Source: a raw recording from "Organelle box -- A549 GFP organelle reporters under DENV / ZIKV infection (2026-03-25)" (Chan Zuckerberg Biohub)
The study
Live A549 human lung adenocarcinoma cells, each well carrying one GFP-tagged organelle marker, were imaged in 3D every 6 h on a spinning-disk confocal under four conditions: two uninfected replicate wells, dengue virus and Zika virus.

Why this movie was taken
It is one field of dengue well C3 (6 fields listed with this marker; they may overlap and are not independent replicates), part of a systematic collection and not chosen for what it shows. Left panel: GFP-tagged ACTB, a marker for the actin cytoskeleton, as a maximum projection that may not span the cells' whole depth; gamma 0.7, fixed contrast, and the brightest parts can saturate. Right panel: label-free phase, one plane, reconstructed from brightfield. No channel reports which cells are infected. Four frames, at 0, 6, 12 and 18 h after the first; filming began a few hours after virus was added, dose not given. Scale 0.353 µm per pixel. Cells can move, divide or detach unseen between frames. No correction for bleaching, drift or focus was added.

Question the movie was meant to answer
Do the GFP-ACTB signal, cell shape and cell number in this dengue-exposed field change over 18 h, and if so how, compared with uninfected and Zika wells?

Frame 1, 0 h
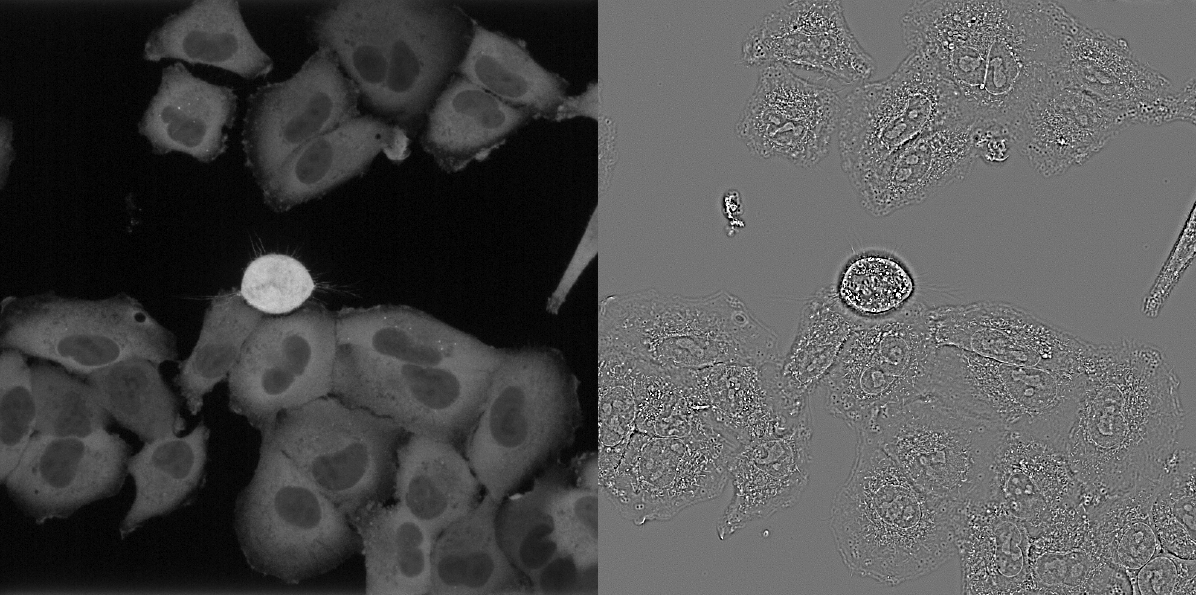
These A549 lung epithelial cells build their shape from actin, which cycles between soluble monomers and filaments: branched networks push out lamellipodia and ruffles, while cortical bundles brace edges and contacts. GFP-ACTB reports both pools. Here it is mostly a diffuse cytoplasmic haze that leaves nuclei dark, suggesting much soluble actin, with modest enrichment at ragged free margins and some cell borders, a few puncta, and no prominent stress fibres.

Dengue is known to replicate its RNA on remodelled ER membranes in the cytoplasm, so any effect on actin could come through altered adhesion, trafficking, stress or death. The experiment asks whether actin, shape or cell number shifts over 18 h, though nothing here reveals which cells are infected.

A few hours after virus addition, most cells are flat, spread and grouped in islands with open substrate between them. Many nuclei are indented or lobed, a baseline feature that cannot be credited to virus. One cell has rounded up, with fine fibres still reaching the substrate and no clear dark nucleus; it is probably in mitosis, its fibres being retraction fibres, although detachment before death remains possible. Its strong signal may partly reflect thickness rather than more actin. The small granular body among the upper cells could be a bleb or a dying fragment.

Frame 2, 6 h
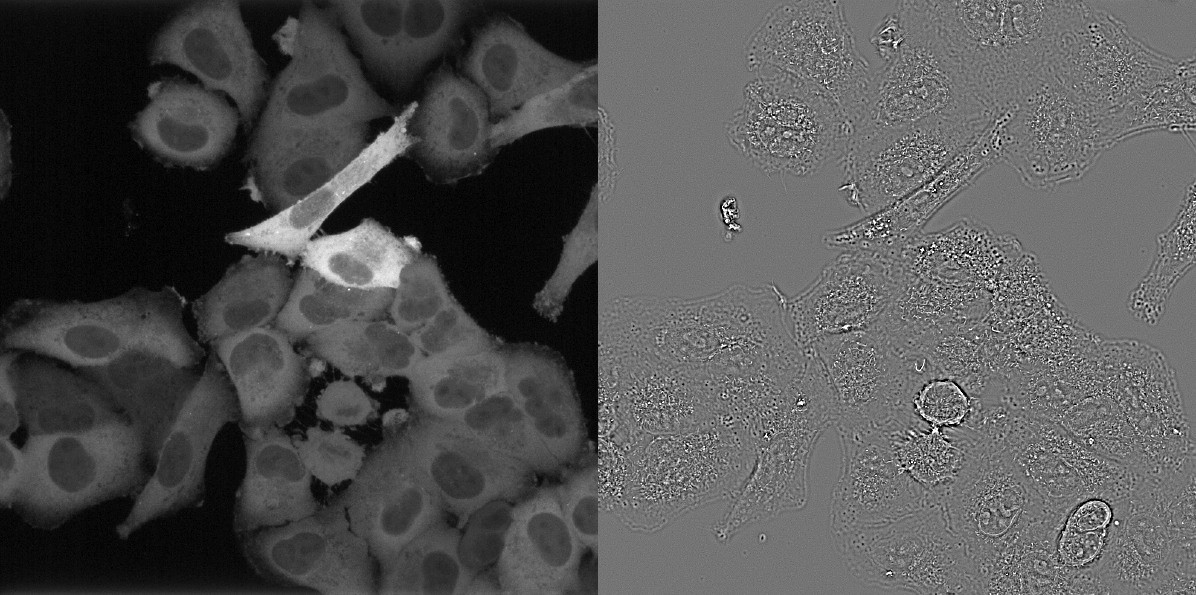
The rounded cell most likely completed mitosis: where it stood, two similarly bright cells now lie side by side, each with an interphase nucleus and linked by short fine processes. After division, the cortex that held the cell round relaxes and new protrusions rebuild adhesion. One probable daughter, stretched along the upper island, and the other, flattened on the lower one, make the first link between the islands. Together they cover about three times the area of the rounded cell at almost the same GFP-ACTB level, four times their neighbours', so they probably inherited high expression.

Within the lower island, a second cell is finishing division. Two compact halves, each with a narrow dark plate where condensed chromatin excludes actin, face one another about 17 µm apart, with a thin bridge in phase. This looks like telophase; the gap around them, crossed by retraction fibres, is probably the footprint their mother gave up on rounding. A rounded pair nearby expresses little GFP-ACTB, but each half has its own nucleus, so it too is probably a new pair of daughters. Visible nuclei have risen from about 28 to 40.

In some cells of the lower island a pale, GFP-ACTB-poor area now sits beside the nucleus, probably a cluster of membranes displacing cytosolic actin. Division and local rounding also occur without virus, so neither identifies a dengue effect.

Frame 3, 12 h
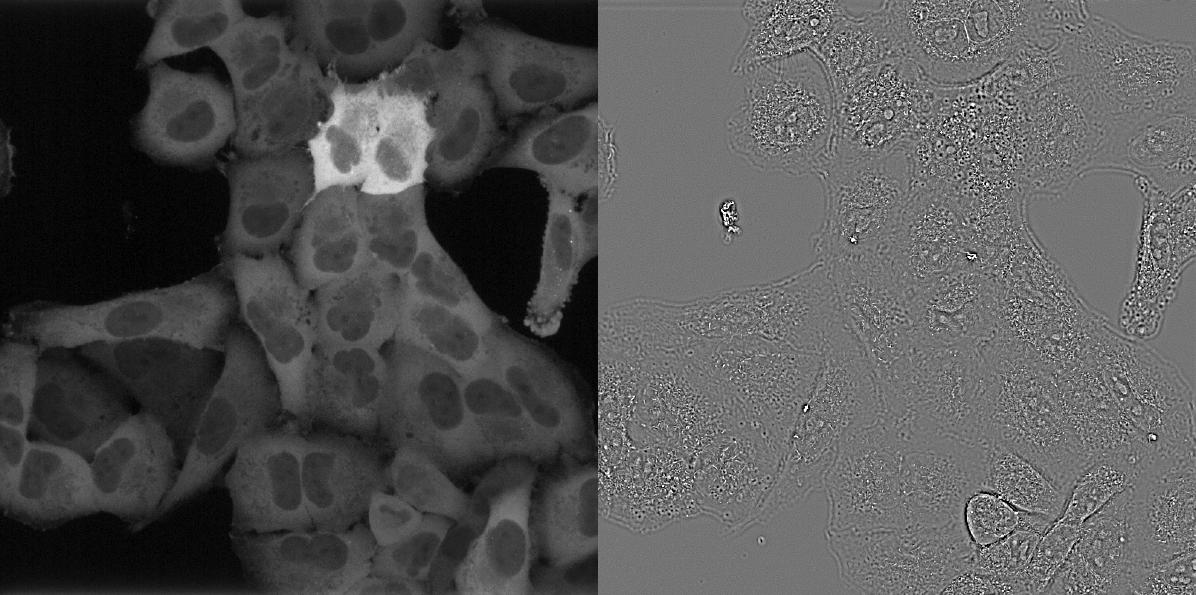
The epithelial cells have joined the two islands through a broad, continuous bridge, probably by protruding, crawling, dividing and forming new contacts; cells now cover about 72% of the field, up from 63%. The two bright probable daughters lie side by side in the upper island, broad and flat; a notch and small gap between their nuclei suggest close apposition rather than fusion. Their persistently high GFP-ACTB supports inherited expression level. The bridge's free margin is now smooth and concave, suggesting tension along it, although no bright actin cable is resolved.

The gap in the lower island has closed over with spread cells, as expected if the telophase pair re-spread. Two cells at its lower edge hold mirror-image nuclei across a straight border, as new sisters often do, though identities are uncertain across 6 h. The GFP-ACTB-poor pair has also flattened, into two dim elongated cells. A brighter compact cell beside them, with a narrow dark chromatin bar, is a different cell, probably in or near mitosis.

The pale juxtanuclear areas are now common in the bridge and lower island, with nuclei bent or lobed around them, so an expanding organelle cluster may be shaping the nuclei.

The narrow cell's knobbly end, now with rounder, bleb-like protrusions, has edged about 5 µm toward the lower island and its nucleus has come into view, so the cell is advancing rather than retracting that end. No field-wide rounding or GFP-ACTB loss is seen.

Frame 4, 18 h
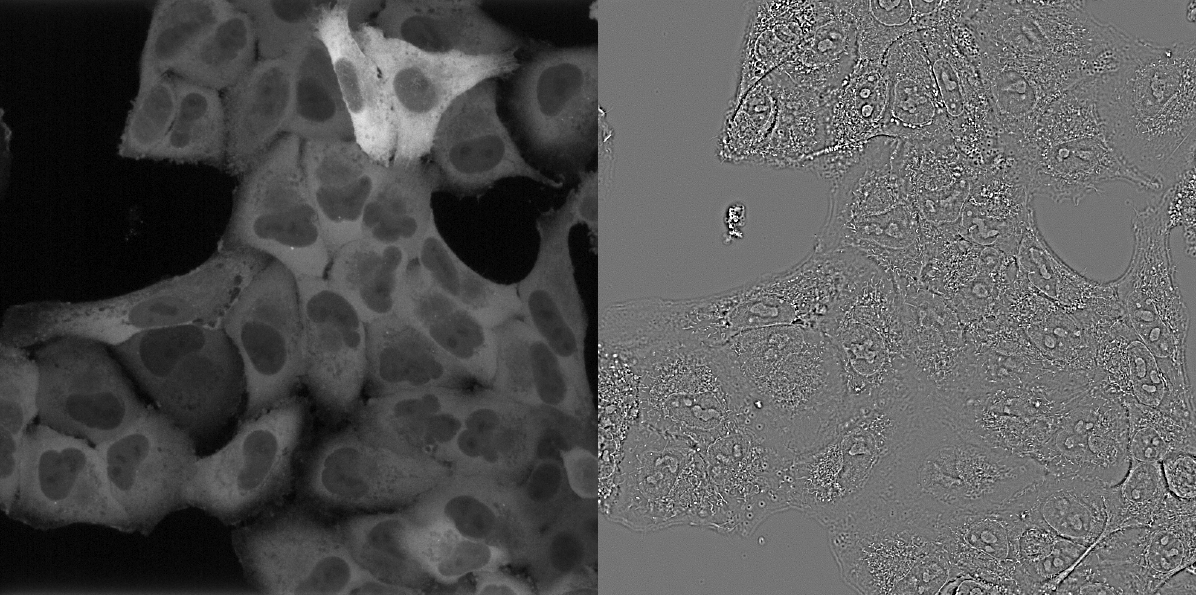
The epithelial sheet is still remodelling, but its growth in the field has levelled off: about 44 nuclei at both 12 and 18 h, and coverage rising only from 72% to 74%. A spread, elongated cell now reaches the lower island from the side where the narrow cell stood. If it is the same cell, its blebbing was transient rather than a step toward death, but a bumpy-edged cell at the field's border is another candidate. The substrate gap is now nearly enclosed, with smooth concave margins suggesting tension, while an adjacent cell trails a thin, probably retracting process into it.

The bright probable daughters have moved and elongated; a persistent seam between them further disfavours fusion. At the upper island's left edge, two small nuclei lie where one cell stood, probably from an unseen division, though neighbour movement is possible.

The clearest change is inside the cells. Across the bridge and lower island, rounded pale areas about 9–20 µm wide sit beside the nucleus, with less GFP-ACTB than nearby cytoplasm, and nuclei curve around them. Dengue is known to gather ER into perinuclear replication compartments (PMC10754076), and these could be such compartments excluding cytosolic actin; Golgi or other membranes would look alike. Most cells otherwise stay spread, with diffuse GFP-ACTB, no obvious stress fibres and no field-wide rounding. There is no overt cytopathic effect after 18 h of filming, but infection is unmarked.

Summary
A549 cells spread, divide and hold contacts by recycling actin between soluble monomers and filaments; GFP-ACTB reports both. At 0 h, separate islands contained mostly flat cells with diffuse signal, modestly enriched at ragged free edges, and one very bright rounded cell. By 6 h, two bright interphase cells lay where it had been, so it most likely divided, and they first linked the islands. A second pair, in the lower island, was in apparent telophase at 6 h, and by 12 h spread cells filled that place. A broad bridge joined the islands by 12 h; growth in the field then levelled off. The bright pair stayed neighbours through 18 h. Throughout, GFP-ACTB stayed mostly diffuse, with no obvious stress fibres. From 6 h on, more and more cells showed a pale, GFP-ACTB-poor area beside the nucleus, with the nucleus bent around it.

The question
Partly. In this field, visible nuclei rise from about 28 at 0 h to 40 at 6 h and 44 at 12 and 18 h; coverage rises from 54% to 74%. Division and entry from outside could both contribute. Coverage also rises over 18 h in three uninfected fields (64 to 80%, 43 to 74%, 31 to 49%) and one Zika field (44 to 63%), so there is no sign of blocked growth or field-wide loss. Median GFP-ACTB per covered area is flat, as in most comparison fields, and rounding is local. The change that may set dengue apart is the pale juxtanuclear area: scored on shuffled cells, 1 of 12 at 0 h, 5 of 14 at 6 h, 8 of 12 at 12 h and 9 of 13 at 18 h here, and 5 of 10 at 18 h in a second field of the same well, against 4 of 37 in three uninfected fields and 2 of 8 in one Zika field at 18 h. These are small samples judged by eye, from one dengue well, with no marker of infection, so this is a lead, not proof of a dengue effect.

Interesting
1. Pale juxtanuclear areas, about 9–20 µm wide, become common (6–18 h). Flaviviruses, dengue included, are known to gather ER into perinuclear replication compartments (PMC10754076), and Zika and West Nile replication vesicles cluster on one side of the nucleus in A549 cells (PMC13288479). Membrane packed there could exclude cytosolic actin and press on the nucleus; enlarged Golgi is an alternative. I am confident of the increase, moderately of the link to infection. Stain dsRNA, NS3, ER and Golgi, and score blind in more wells.

2. Nuclei are more often lobed at 18 h than at 0 h (7 of 13 against 2 of 12), but uninfected fields show a rise too (8 of 23 against 3 of 22), so crowding or division may explain part of it. I am confident of the shapes, not of a viral cause. Score lamin and DNA in 3D with viral antigen, at matched density.

3. A high GFP-ACTB level, about four times that of neighbours, probably persists through division, and the probable sisters remain adjacent (0–18 h). An uninfected field also holds clustered bright cells, so stable expression differences are the likely cause. I am fairly confident of the brightness, less of the lineage. Track cells every few minutes with a nuclear marker.

